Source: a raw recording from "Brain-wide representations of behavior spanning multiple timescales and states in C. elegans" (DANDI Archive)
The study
The authors record calcium across the head neurons of freely crawling adult C. elegans while measuring locomotion and feeding, and ask how neurons represent behaviour, over which timescales, and how this depends on the animal's state. Some animals received a heat pulse; this one did not.

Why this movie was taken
One recording of the collection, spontaneous behaviour, young adult, NeuroPAL strain SWF702; not chosen for what it shows. Nuclei carry GCaMP (brighter with calcium) and calcium-insensitive red proteins. Left: GCaMP as recorded, turning with the head. Top right: the same, centred and rotated to hold the head roughly still. Bottom right: red markers, aligned alike; changes shared with it are motion or focus. 100 frames, 0.6 s apart, 0 to 59.57 s, from volumes 561-660 of 1600. Depth maximum projection, lightly smoothed, fixed contrast, displayed pixel 0.36 µm; depth is lost, fast movement smears nuclei, neurons are not identified, and motion and bleaching are uncorrected beyond rigid alignment. Separately scored reversals (over 1 s): 0.0-6.0, 14.4-22.9, 24.7-31.9, 44.5-59.6 s. Pumping, measured separately, averaged 0.2-1.9 per s in 6 s bins.

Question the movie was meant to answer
Does GCaMP brightness of any nuclei change independently of the red channel, and if so, does it relate to crawling direction or feeding?

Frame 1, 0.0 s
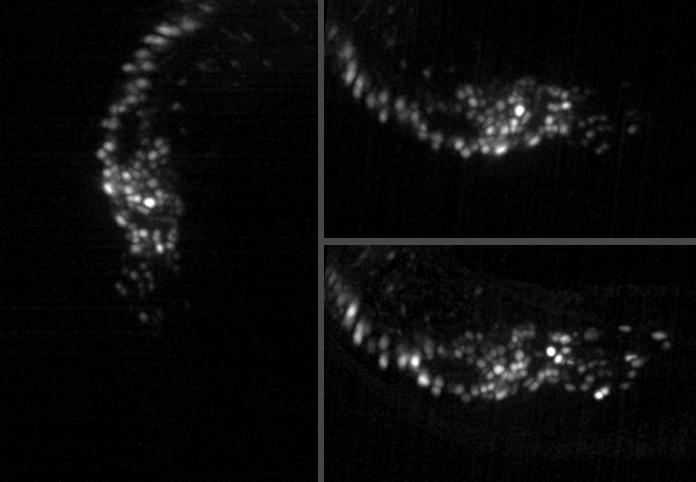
The head nervous system of a crawling *C. elegans* is on view, each spot being a nucleus, mostly neuronal. Nuclei pack into ganglia around the pharynx; the darker band between the dense cluster and the next group toward the nose is probably the nerve ring, where neurites synapse and nuclei are scarce. Sparser nuclei continue toward the nose, and a single-file chain trailing back along the outside of the body bend is probably the ventral cord, whose motor neurons drive the body wall.

In other work, command circuits including AVA are active in reversals, while AVB and RIB favour forward crawling; the pharynx's own small nervous system, with MC and M3, tunes pumping. Opening calcium channels or releasing stores raises calcium, which nuclear GCaMP reports smoothed over about a second. The experiment asks which nuclei follow direction or feeding independently of the red reference.

The worm is now in a scored reversal, lasting until 6.0 s. One nucleus just behind the presumed nerve ring outshines the rest in GCaMP without matching dominance in the red markers, whereas several red-bright nuclei near the nose are dim in GCaMP. High calcium would explain this, but so would unequal expression; only changes over time, especially when the reversal ends, can separate them.

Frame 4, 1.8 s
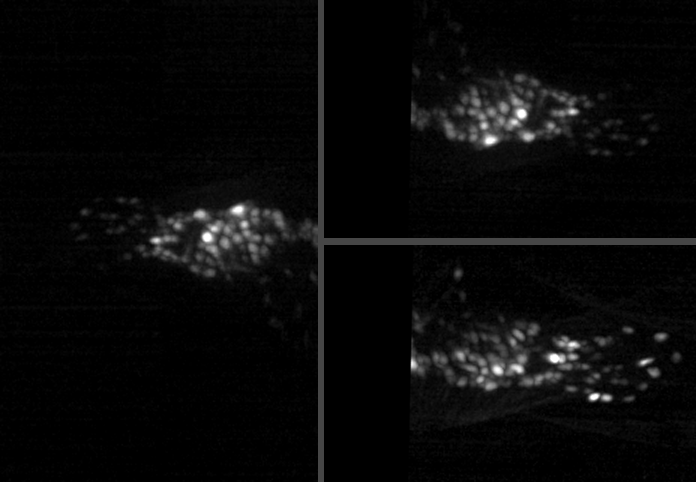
The worm is backing out along its own curved track. Over 1.8 s the head swings through about 100°, from along one arm of the body bend to along the other, following the trunk. The bend behind the head reaches the ganglia by 1.2 s and the head is nearly straight by 1.8 s, as expected if the reversal wave runs from tail to head. Ventral cord motor neurons probably drive that wave, but their nuclei smear and then leave the field, so their calcium cannot be followed.

Two nuclei on the ganglion's cord-side edge, presumably ventral, stand out more in GCaMP from 1.2 s. The rear one gains about a fifth while its red signal stays flat. The front one gains almost half while its red rises by a fifth, so part of its gain is geometric. This suggests calcium entry in reversal- or head-bending-related neurons, although head roll or overlapping nuclei contribute. The brightest nucleus behind the presumed nerve ring stays bright throughout, so its link to reversal remains untested. Nothing here isolates a feeding signal.

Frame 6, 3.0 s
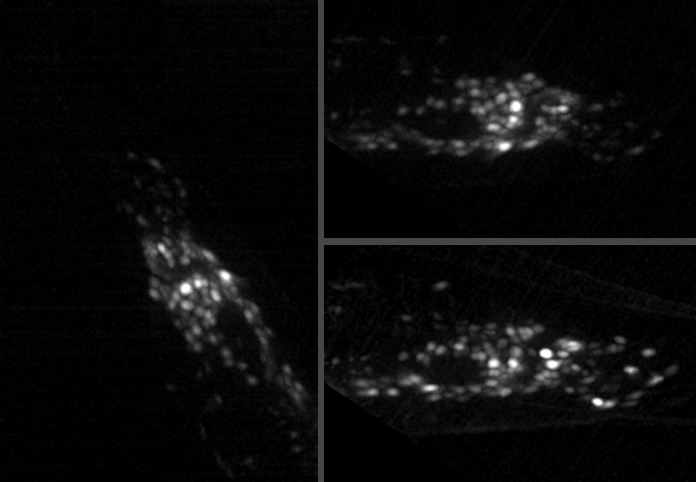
The worm is still in its scored reversal, and the head keeps swinging, turning by several tens of degrees in 1.2 s as the trunk behind it draws into a new line. The bending of the head tissue probably reflects alternating muscle contraction under motor neuron control. The ganglia behind the presumed nerve ring spread apart, exposing a nucleus-poor oval, probably the pharynx's terminal bulb, bordered on the cord side by a file of nuclei running back into the trunk. The red markers show the same opening, so it is tissue geometry, not calcium.

On the presumed ventral edge, the front nucleus noted earlier has lost its prominence by 2.4 s, but its red signal falls nearly in proportion, so this is mostly movement or roll and does not show a drop in calcium. The rear one stays bright while its red weakens, so its calcium is probably still rising as the reversal continues. The brightest nucleus behind the nerve ring persists. Some nuclei along the cord are back in view, but too briefly to judge their calcium, and pumping cannot be resolved here.

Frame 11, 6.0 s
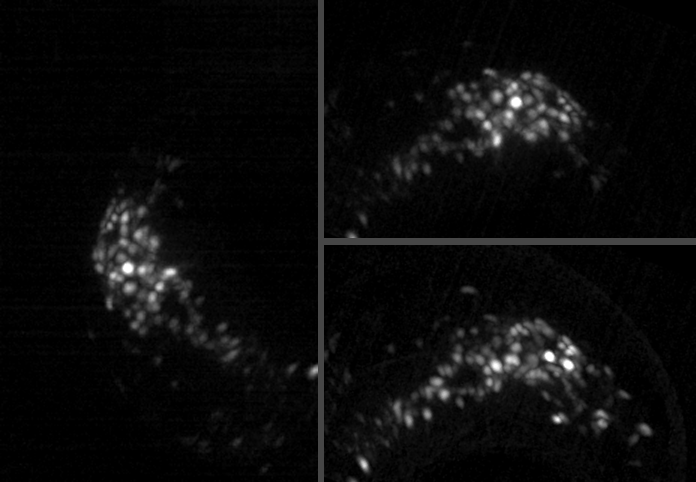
The reversal is ending with the head drawn into a deep bend toward the presumed ventral side. The nose begins curling that way by about 4.2 s, and the sharpest step comes between 5.4 and 6.0 s, when the ganglia arch over the bend and the terminal-bulb gap is largely hidden in both channels. Ventral head and neck muscles are probably contracting while the dorsal ones relax. In other work, reversals often end in a ventral turn that reorients the animal, but no completed turn is visible yet.

The rear ventral-edge nucleus is brilliant at 3.0 to 3.6 s, then dims by about a fifth in GCaMP. Its red dims by at least as much, so tissue movement explains the loss, and relative to red its calcium is still at its highest as the reversal ends. That fits a neuron whose calcium builds up during backward crawling. Its front neighbour keeps a steady, modest signal, giving no sign of following the bend. The brightest nucleus stays dominant to 6.0 s, too bright on this display for small changes to show, so no link to direction is apparent yet.

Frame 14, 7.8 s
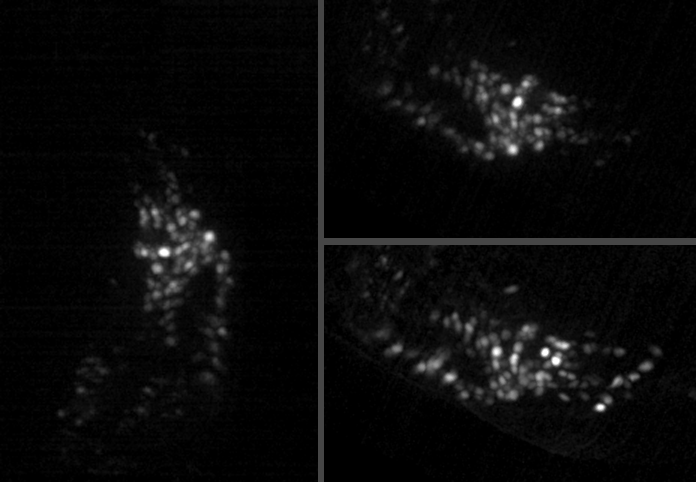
The worm has left the scored reversal and unwound its ventral head bend instead of deepening it into a turn. The bend is still present at 6.6 s, but by 7.8 s the neck curves the opposite way, with the cord-side nuclei along its outer edge. Dorsal neck muscles have probably taken over from ventral ones, as in the alternating head bends of forward crawling. The terminal-bulb gap reopens in both channels, so that is tissue geometry.

The brightest nucleus still dominates 1.8 s after the reversal ended, apart from smearing at 7.2 s. This argues against simple reversal activity, though slow calcium decay remains possible. A ventral-edge nucleus, probably the earlier rear one, is prominent at 7.2 and 7.8 s, but its red has also risen. Its GCaMP relative to red is lower than at the reversal's end, as expected if reversal calcium is decaying slowly in the nucleus. The smear at 6.6 s and the changing bend leave some doubt about its identity. No feeding link is visible.

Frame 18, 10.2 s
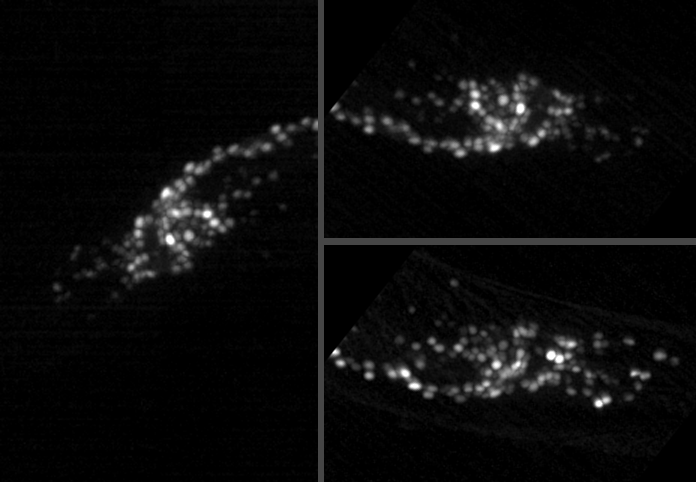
The worm has swung its head through about 100° in 2.4 s, probably turning dorsally as it crawls forward: the presumed ventral cord stays along the outer edge of the neck bend while the trunk sweeps behind the head. Sustained dorsal neck contraction would produce this turn, so the ventral bend at the reversal's end did not set the new heading. The bend has become shallower by 10.2 s.

Two neighbouring nuclei at the rear of the ganglia, on the side away from the cord, stand out increasingly in GCaMP from 9.0 s, roughly doubling from 8.4 to 10.2 s while their red stays dim. Calcium is probably rising in them, related to either forward crawling or the dorsal turn.

The brightest nucleus remains prominent well after the reversal, further weakening simple reversal coding for it. A ventral-edge nucleus is also bright, but its red has nearly doubled since the reversal's end, probably because cord nuclei now crowd or overlap it. Relative to red its GCaMP keeps falling, which still fits slow decay after the reversal. No feeding relation is discernible.

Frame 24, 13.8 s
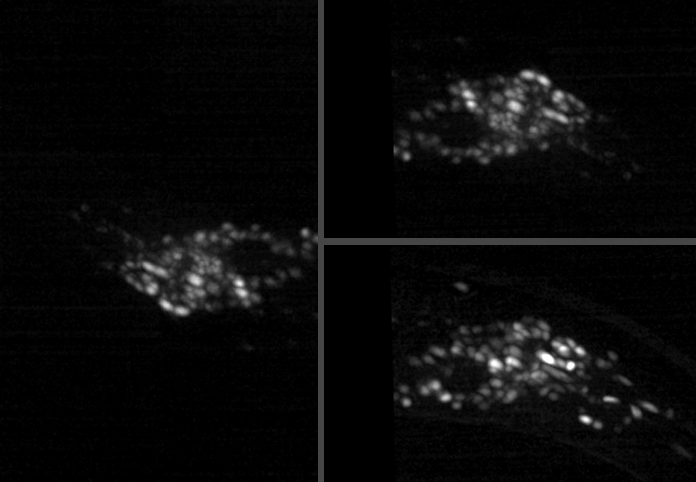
The worm is still crawling forward, 0.6 s before its next scored reversal. It unwinds the dorsal neck bend gradually to 12.6 s, then whips the nose ventrally by 13.8 s. Ventral head muscles have probably taken over from dorsal ones.

The ventral-edge nucleus fades in GCaMP from about 11.4 s and is no longer prominent by 13.2 s. Its red falls too, though less, so this combines movement with a continuing slow calcium decline since the reversal; bend coding is not needed. A small group at the front dorsal edge brightens to 13.8 s. Its GCaMP gains on red from 10.2 to 11.4 s, as the dorsal bend flattens, but the final brightening during the whip is largely shared by red.

The two rear dorsal nuclei stay among the brightest as the neck straightens, favouring a forward-crawling link over the dorsal turn, although they have dimmed by about a quarter by 13.8 s. The brightest nucleus loses dominance at 13.8 s, but its red drops by a similar fraction, so movement or roll explains this better than a calcium fall. No feeding signal emerges.

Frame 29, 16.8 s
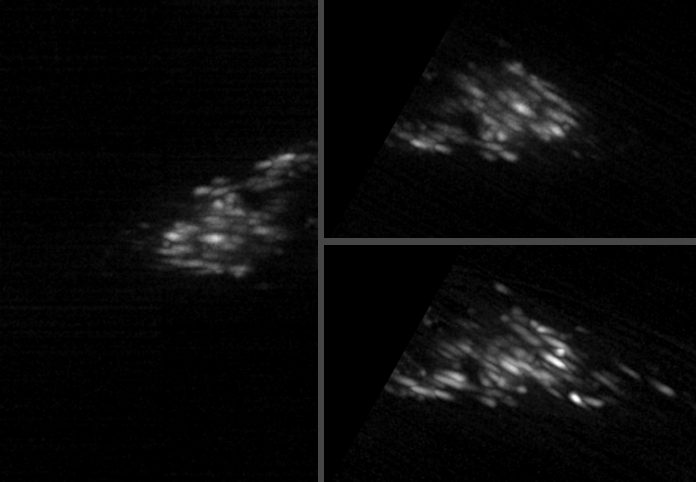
The worm has begun its second scored reversal (14.4 s). The trunk turns and shifts first, while the nose stays ventrally bent; the rear ganglia smear at 15.6 s with the front still sharp. By 16.8 s the whole head is drawn back toward the trunk, nuclei smeared lengthwise. This fits a wave of contraction reaching the head from behind, presumably driven by backward-crawling motor neurons.

The two rear dorsal nuclei are still bright at 14.4 s, weaken by 15.0 s and no longer stand out at 16.2 s, without an obvious matching red loss. A calcium fall around reversal onset strengthens their forward-crawling link, though 16.2 s is blurrier and the head is reorienting.

The brightest nucleus is again the brightest by 16.2 s, but only relative to dim neighbours: it stays about a quarter below its earlier level, and its red has dropped in proportion. Its position or depth has probably changed, so nothing here ties its calcium to direction. No ventral-edge nucleus regains the prominence seen in the first reversal, so reversal alone is not enough to activate those cells. Feeding remains unresolved.

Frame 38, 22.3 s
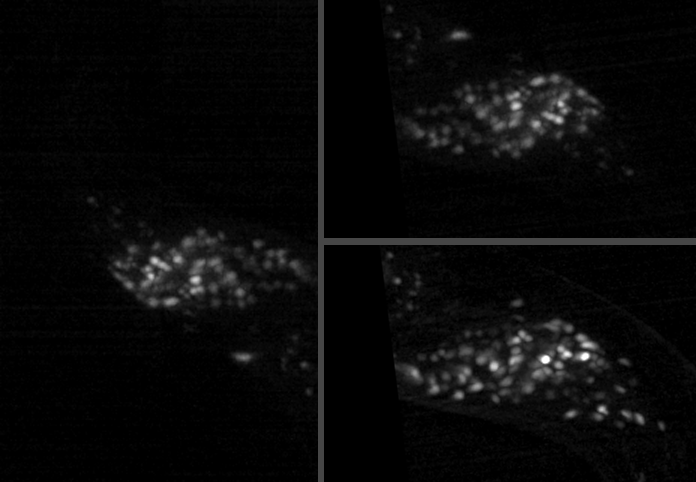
The worm is still reversing, 0.6 s before the scored end, but not smoothly. Its head is almost stationary from 18.1 to 18.7 s, then turns by roughly 50° by 22.3 s. The rear ganglia sweep and smear at 21.7 s while the front stays sharper, again fitting a bend arriving from behind. The neck now curves dorsally while the nose remains flexed ventrally. Sparse nuclei on the dorsal side are probably a looped-back stretch of trunk or tail. One elongated body among them is bright in GCaMP with no clear red match, so calcium, weak red expression or autofluorescence could explain it.

In the sharp pause, the two rear dorsal nuclei still do not stand out, so blur is an unlikely cause of their fading, supporting the forward-crawling link. Several front nuclei now rival the previously dominant nucleus, which is dimmer in both channels. One of them, just in front of the nerve ring on the ventral side, has hardly any red signal, and may carry calcium linked to the sustained ventral nose flexion. No feeding signal is discernible.

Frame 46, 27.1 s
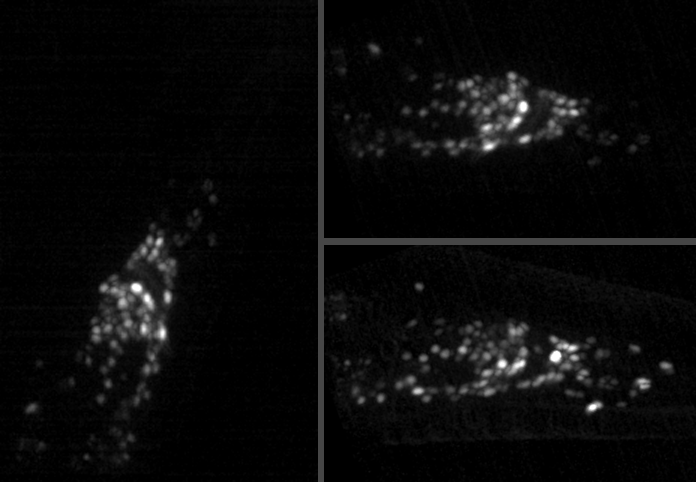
The worm ends one reversal at 22.9 s, pauses or briefly goes forward, and reverses again from 24.7 s. It relaxes the ventral nose flexion and then its dorsal neck bend, so head and neck are nearly in line by 27.1 s, probably as contraction evens out across the body.

The two ventral-edge nuclei brighten in GCaMP as the reversal proceeds, the rear one most: it nearly doubles between 24.1 and 27.1 s while its red hardly changes. A nucleus just ventral to the brightest one strengthens over the same seconds. Calcium is probably rising in reversal-related neurons, although their silence in the second reversal rules out simple reversal coding. The brightest nucleus recovers by 23.5 s, before reversal resumes, but its red recovers too, so this is mostly geometry. The rear dorsal pair does not clearly recover in the brief gap, a weak test of forward coding.

The GCaMP-only body moves away from the ganglia as the dorsal side lengthens, so it probably lies in this same trunk, not a looped-back stretch as I suggested; gut autofluorescence is possible. Feeding remains unresolved.

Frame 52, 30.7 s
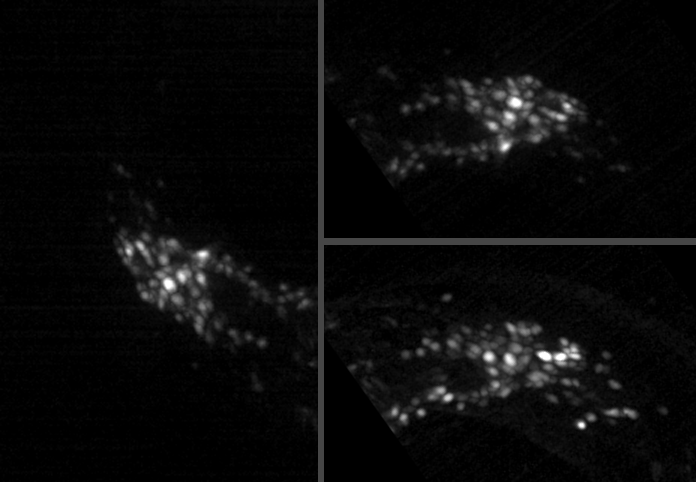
The worm is still reversing, and a ventral bend now passes into its neck. Cord-side nuclei in the trunk swing ventrally first, by about 29.5 s, and by 30.7 s the trunk, ganglia and flexed nose form one ventrally concave arch. This again fits a wave travelling from tail to head, with ventral neck muscles probably shortening as the dorsal ones lengthen. The terminal-bulb gap widens in both channels, so that is geometry.

The front ventral-edge nucleus fades in GCaMP from 29.5 s, but its red weakens over the same steps to 30.1 s, so movement into the bend accounts for much of the loss. The rear one stays bright, with GCaMP about one and a half times its red signal, as high as in the first reversal. Its persistence while the neck bends ventrally supports a reversal-related calcium rise over a bend signal, although its silence in the second reversal remains unexplained.

The brightest nucleus stays dominant, and the rear dorsal pair stays unremarkable, consistent with forward coding. No feeding signal can be isolated.

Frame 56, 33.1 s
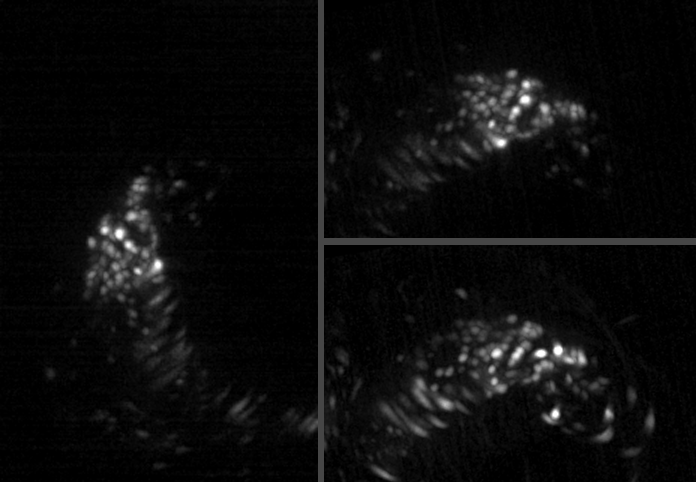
The worm has ended its reversal (31.9 s) and is folding its head into a deep ventral turn. The head first keeps following the arching trunk, then from 31.9 to 33.1 s swings ventrally by about 110°. By 33.1 s the nose hooks beneath the ganglia in red, and trunk nuclei smear as the body sweeps sideways. Ventral head and neck muscles are probably contracting strongly while the dorsal ones lengthen; in other work, RIV is among the neurons related to turns (PMC8439659), and ventrally biased head motor neurons such as SMDV probably contribute. The terminal-bulb gap is hidden in both channels, so that is folding.

The rear ventral-edge nucleus stays brilliant in GCaMP through reversal end and into the fold, without comparable red dominance. Its calcium therefore does not switch off with the change of direction, although slow nuclear decay could bridge 1.2 s. The usual brightest nucleus persists, while a more dorsal neighbour brightens at 33.1 s, possibly through overlap. The rear dorsal pair has not clearly recovered, but turning is a poor test of forward coding. Feeding remains unresolved.

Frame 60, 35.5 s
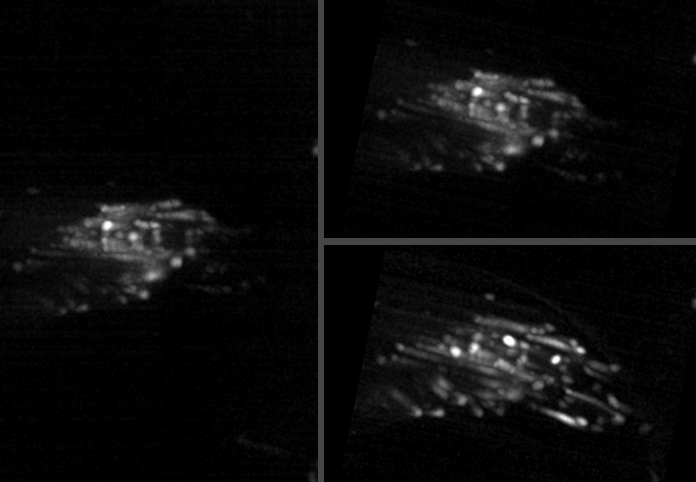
The worm is carrying its ventral turn further. The head swings about another 65° ventrally between 33.1 and 34.9 s, until it points roughly back alongside the more posterior trunk that crosses the field at 33.7 s. This is an omega-like posture. The nose unhooks as the turn proceeds, visible in red, so ventral contraction is probably relaxing at the front while the bend is passed to the neck and trunk. Lengthwise streaking at 35.5 s suggests the head is then moving fast along its own axis, probably forward.

A nucleus just in front of the nerve ring, on the ventral side and dim in red, brightens in GCaMP from 33.7 to 34.3 s. It is still distinct at 35.5 s beside the usual dominant nucleus, which lies behind the ring. Calcium is probably rising in a cell involved in, or informed of, the ventral turn, as RIV or a ventral head motor neuron would be. The rear ventral-edge nucleus dims from 33.7 s and is no longer brilliant by 34.9 s. Its red falls too, but less, so reversal-related calcium is probably starting to decay. The forward-crawling link stays untested, and feeding remains unresolved.

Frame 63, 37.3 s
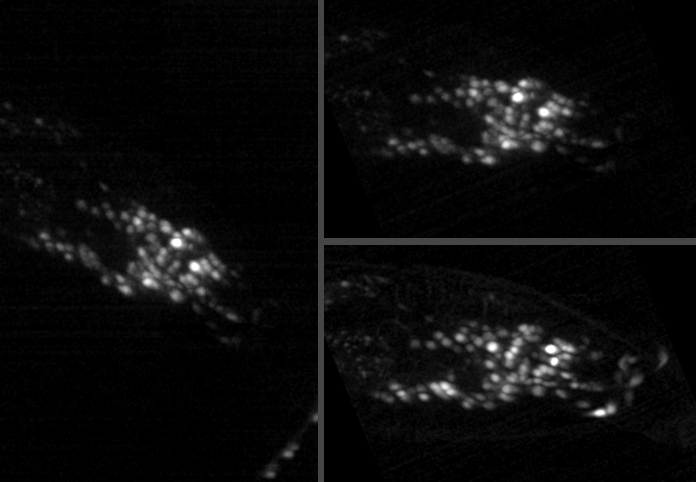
The worm reaches the limit of its ventral turn. The head swings about 40° further ventrally by 36.7 s, making some 220° since the reversal ended, with the nose still flexed that way, then largely straightens by 37.3 s. The ventral bend is probably passing back along the body while the front relaxes. A file of nuclei, probably the cord of the worm's own looped posterior body, comes close ahead of the nose. The terminal-bulb gap reopens in both channels, so it is geometry.

Two nuclei are brightest in GCaMP, at a steady spacing. The rear, more dorsal one is the usual dominant nucleus behind the nerve ring. The other is the low-red nucleus in front of the ring, which has risen further since 35.5 s while its red stays dim, so this is a strong red-independent GCaMP rise, best explained by calcium tied to the ventral turn. Its very low red level makes overlap an unlikely cause.

No ventral-edge nucleus stands above its red signal, consistent with calcium falling after the reversal. The rear dorsal pair is not clearly prominent 5.4 s after reversal, which weakens simple forward coding. Feeding remains unresolved.

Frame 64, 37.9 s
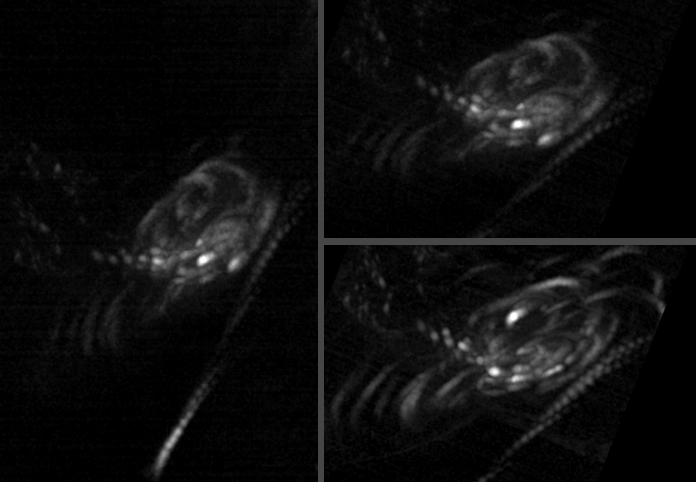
The head is now moving too fast for most of its calcium to be read, with nuclei displaced by tens of micrometres within 0.6 s. They trace nested arcs and loops in both channels, and the curvature shows that the motion changes direction within one volume. The head has begun to swing back dorsally, by about 45° since 37.3 s, so dorsal muscles are probably taking over from ventral ones; a tracking-stage correction could add to the motion. The beaded line beside the head runs where the looped posterior body lay at 37.3 s. It is probably that body's cord nuclei, caught plane by plane as they slide. Its straight path differs from the head's arcs, so the worm's parts were not moving as one.

Two nuclei still stand out in GCaMP without matching red dominance. Their spacing matches the bright pair of 37.3 s, so they are probably the usual dominant nucleus and the turn-related one in front of the nerve ring. The apparent loss of the other nuclei is smearing, so neither direction nor feeding can be tested here.

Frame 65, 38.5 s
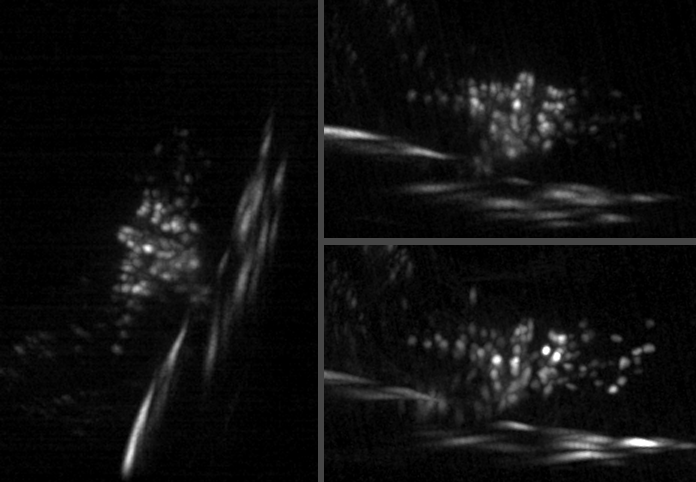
The worm is swinging its head dorsally out of the ventral bend, about 100° since 37.3 s, while another stretch of its body slides rapidly past. Ganglion nuclei are sharp again, but beside the head several nuclei draw out into long parallel streaks in both channels, so parts of the animal are moving relative to each other. After a ventral turn of more than 180°, head and posterior trunk would travel in nearly opposite directions during forward crawling, which probably explains the sliding. The streaks lie on the head's ventral side, where the posterior cord file had been approaching, so the head probably met its own body there without crossing it.

The nucleus near the middle of the ganglia is again brightest in GCaMP over only moderate red, but its lead is reduced. The turn-related nucleus in front of the nerve ring no longer stands out. Its calcium may have fallen as the ventral bend is released, though head roll could hide it. No ventral-edge nucleus is brilliant, consistent with low activity outside reversals. One rear dorsal nucleus begins to show, and feeding remains unresolved.

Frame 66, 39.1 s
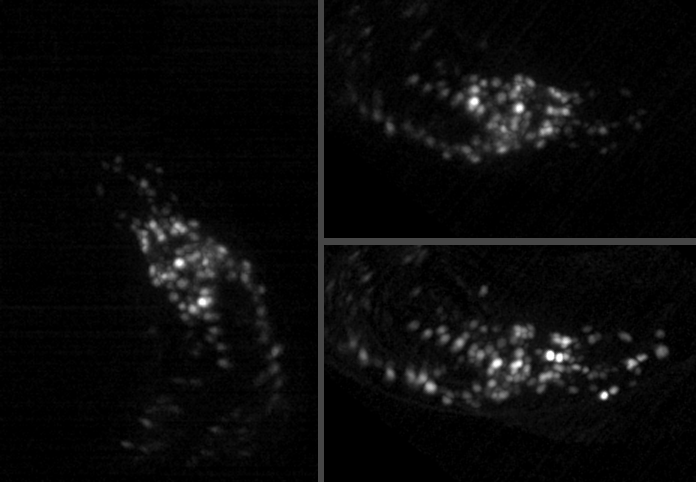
The head continues its dorsal swing, a further 50°, so dorsal neck muscles are probably still shortening as the worm crawls forward out of its turn. Since 37.3 s it has swung back about 150°, undoing most of the ventral turn's change in head direction. The gap around the presumed terminal bulb is open, and a long file of nuclei curves back into the trunk along the outer edge of the bend, the better candidate for the ventral cord. The posterior body no longer lies beside the head, so the two have separated.

Two nuclei dominate GCaMP: the usual one mid-ganglia and another at the rear, away from the cord, with a bright neighbour and only modest red signal. The rear one probably belongs to the rear dorsal pair. It has brightened by more than half since 38.5 s, so its calcium is recovering about 7 s after reversal, which revives the forward-crawling link, perhaps delayed by the turn, though the earlier blur hides the start of the rise. No ventral-edge nucleus is brilliant, again consistent with reversal-related activity. Feeding remains unresolved.

